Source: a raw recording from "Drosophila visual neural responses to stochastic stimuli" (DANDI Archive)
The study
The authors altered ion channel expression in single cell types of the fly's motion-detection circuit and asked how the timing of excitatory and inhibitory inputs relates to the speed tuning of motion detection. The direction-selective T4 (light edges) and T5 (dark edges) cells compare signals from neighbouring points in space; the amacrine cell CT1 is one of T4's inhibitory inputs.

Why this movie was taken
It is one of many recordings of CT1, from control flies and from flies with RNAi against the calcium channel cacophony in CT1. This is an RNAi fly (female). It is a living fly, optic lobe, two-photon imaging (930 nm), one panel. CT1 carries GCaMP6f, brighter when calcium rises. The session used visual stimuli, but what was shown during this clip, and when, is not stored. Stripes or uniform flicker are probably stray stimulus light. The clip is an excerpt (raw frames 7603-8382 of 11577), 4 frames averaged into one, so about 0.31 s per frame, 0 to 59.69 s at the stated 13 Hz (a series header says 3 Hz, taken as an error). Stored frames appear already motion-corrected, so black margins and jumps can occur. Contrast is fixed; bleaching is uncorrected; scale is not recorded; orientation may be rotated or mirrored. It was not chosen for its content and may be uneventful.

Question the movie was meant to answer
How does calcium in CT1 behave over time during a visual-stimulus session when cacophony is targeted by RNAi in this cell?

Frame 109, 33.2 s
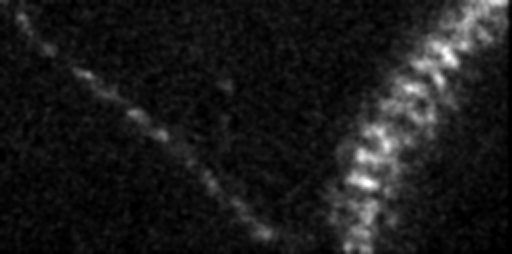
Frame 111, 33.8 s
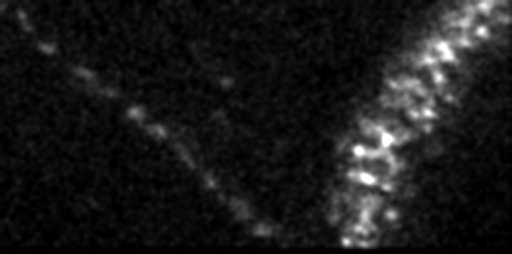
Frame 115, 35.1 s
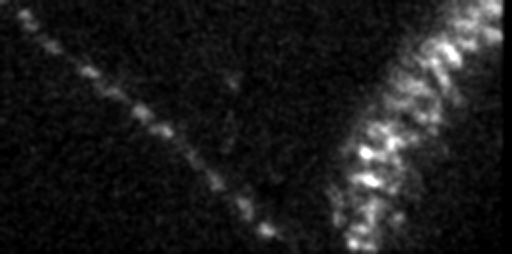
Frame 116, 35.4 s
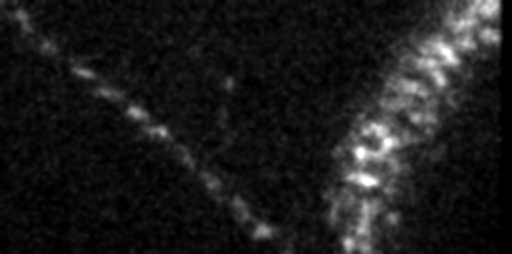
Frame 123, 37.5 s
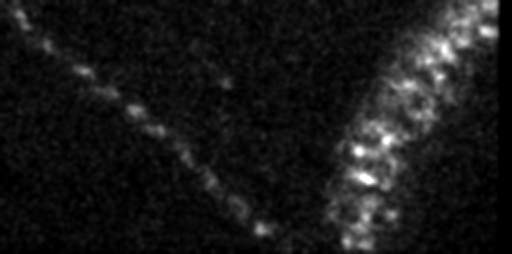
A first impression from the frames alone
Thin stratum dips as the broad one rises, then rises late itself, in two of three shared events. Seen: near 50.8 s the thin stratum falls to about half while the broad one climbs, then recovers and peaks later (53.8 s against 52.9-53.2 s). A smaller brief dip at 32.9 s accompanies the second broad rise, also followed by a late gain. The opposition may therefore not be a single occurrence. Known: CT1 responds to increments in the medulla and decrements in the lobula. Inference: an opposite-sign visual response followed by a shared slower rise would give this biphasic course. Brain tilt, defocusing one stratum and focusing the other, is a serious alternative because movement is present or begins close to both dips.

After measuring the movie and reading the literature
Thin layer briefly dims as broad layer turns brighter
In one of three bright responses of a fly visual neuron, the thin layer dimmed strongly for about one second at the inferred stimulus onset, while the broad layer dimmed only slightly and then brightened; opposite movement lasted about one frame, and a brief focus shift is not excluded.

What could not be tested comes first: the stimulus, the identity of the layers and depth motion are unknown, and the available focus test is weak.

CT1 is a wide amacrine cell with arbors in medulla and lobula (established knowledge). The broad columnar and thin beaded strata are probably those arbors, but no marker proves it.

The claim was that the thin stratum dips as the broad one rises in two of three shared events. Clear opposition is present in one of three. Near 50.8 s the thin stratum fell from about 1.05 to 0.62 of its median, the lowest value in the clip, and recovered by 51.4 s. The broad stratum also fell first, by about 13%, then turned upward; the two move in opposite directions for about one averaged frame. The dip at 32.9 s is one frame within a low stretch. The clip also opens with the thin stratum low and the broad one rising, but without a baseline.

The most useful new fact is a stimulus clock. Stray light makes the background fluctuate for about 5 s and fall quiet for about 5 s. All three broad rises fall in active epochs. After the five onsets with a baseline, the thin stratum falls every time, by about 0.1 in four and 0.22 at 50 s; the broad stratum falls in four of five by the same measure. This favours a shared suppression at onset, deeper in the thin stratum once, with the broad one turning into a rise sooner, over a true opposite-sign drive.

Focus loss remains the serious rival. In the dip the thin stratum keeps its cross-profile, at the upper edge of the null; its three-frame texture matches simulated dimming and a dot between the strata does not dim. Against this, frame 166 is marginally below simulation, the dip is uneven, and broad texture changes at frames 164-165. Dips in a sister RNAi movie, presumed to be motion, dim both strata, but the texture test detects only three of six such frames in each stratum. I put a real calcium response at about 60%, motion at about 30%.

Averaging four frames limits the timing, and the excerpt cut off the first event; neither creates a drop of several frames, but uncorrected depth motion could.

PMC8371135, the nearest paper opened, reports that lobula CT1 terminals decrease to ON bars at the receptive-field centre and increase in the surround. What is left as new is only the relative timing of two strata in one event. The source paper could not be read. No other movie repeats the pattern and only one could test it. Nothing here speaks to cacophony.

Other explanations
1. Brief focus shift or tilt deepening the thin dip, about 30%. FOR: rec_15983409 has four dips of about 1 s (down to about 0.3-0.6) in both strata at different stimulus phases, presumed motion. Both strata fall together at 50.15 s here; broad texture changes then; a thin layer is lost more easily. The texture test has limited power: among six frames of the presumed-motion dips it went to or below the pure-dimming minimum in 3 of 6 (left stratum) and 3 of 6 (right), so passing it does not exclude motion. AGAINST: 5 of 5 onset falls; kept width; dot unchanged; broad at 50.8 s falls only 13% and is rising.
2. Opposite-sign drive to the two arbors, about 15% (part of the 60% above). FOR: thin falls while broad rises at frame 166, and thin is low in event 1. AGAINST: one frame of clear opposition in 1 of 3 rises; broad falls first; thin also falls in epochs where broad never rises.
3. Background subtraction or stray light, under 5%: the dip is present without subtraction.
4. Moving stimulus sweeping the map, under 10%: half-rise times in broad segments differ by under 0.35 s (events 1, 3) and 0.5 s (event 2), with no ordered progression.

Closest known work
Nearest: PMC8371135 (opened; passages around CT1 only). CT1 terminals in lobula layer 1 respond positively to OFF bars, decrease to ON bars at the OFF receptive-field position, and respond positively to ON bars in the surround. SAME: stimulus-driven decreases and increases of CT1 calcium. DIFFERS: bars, lobula only, no simultaneous medulla recording in the passages read, no RNAi. LEFT AS NEW: only the relative timing of two strata recorded together, in one event.
PMC7655108 (opened, a check, passages only): CT1 gives GABAergic input to T4 and T5 dendrites; cacophony mediates presynaptic calcium influx; no CT1 recordings in the passages read.
PMC13211874 (opened, a check, passages only): CT1 as suggested null-direction suppression, citing Meier and Borst 2019.
Meier and Borst 2019 (compartmentalised CT1, ON in medulla, OFF in lobula) is background knowledge; not found in the open collection, so a lead only.

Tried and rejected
First script failed; replaced. Background as luminance proxy for ON/OFF sign: correlation only at zero lag (0.38 thin, 0.20 broad), which stray light added to the unsubtracted signal would give, so no sign is assigned. Travelling wave: none. The 32.9 s dip as a separate event: rejected. Aligning sessions between flies by raw frame number: stimulus phases disagree. Focus test checked on presumed-motion dips of rec_15983409: fires in only about half of frames, so its weight was reduced. An earlier statement of mine that broad texture stays intact through the dip was too strong: it holds for frames 166-167, not 164-165. Processing: no duplicated frames. Four-frame averaging (0.31 s) can blur onset order and cannot create a drop of several frames, but motion within an average could mimic dimming. Excerpting removed the baseline of event 1. Single-plane imaging with stored registration cannot correct movement in depth.

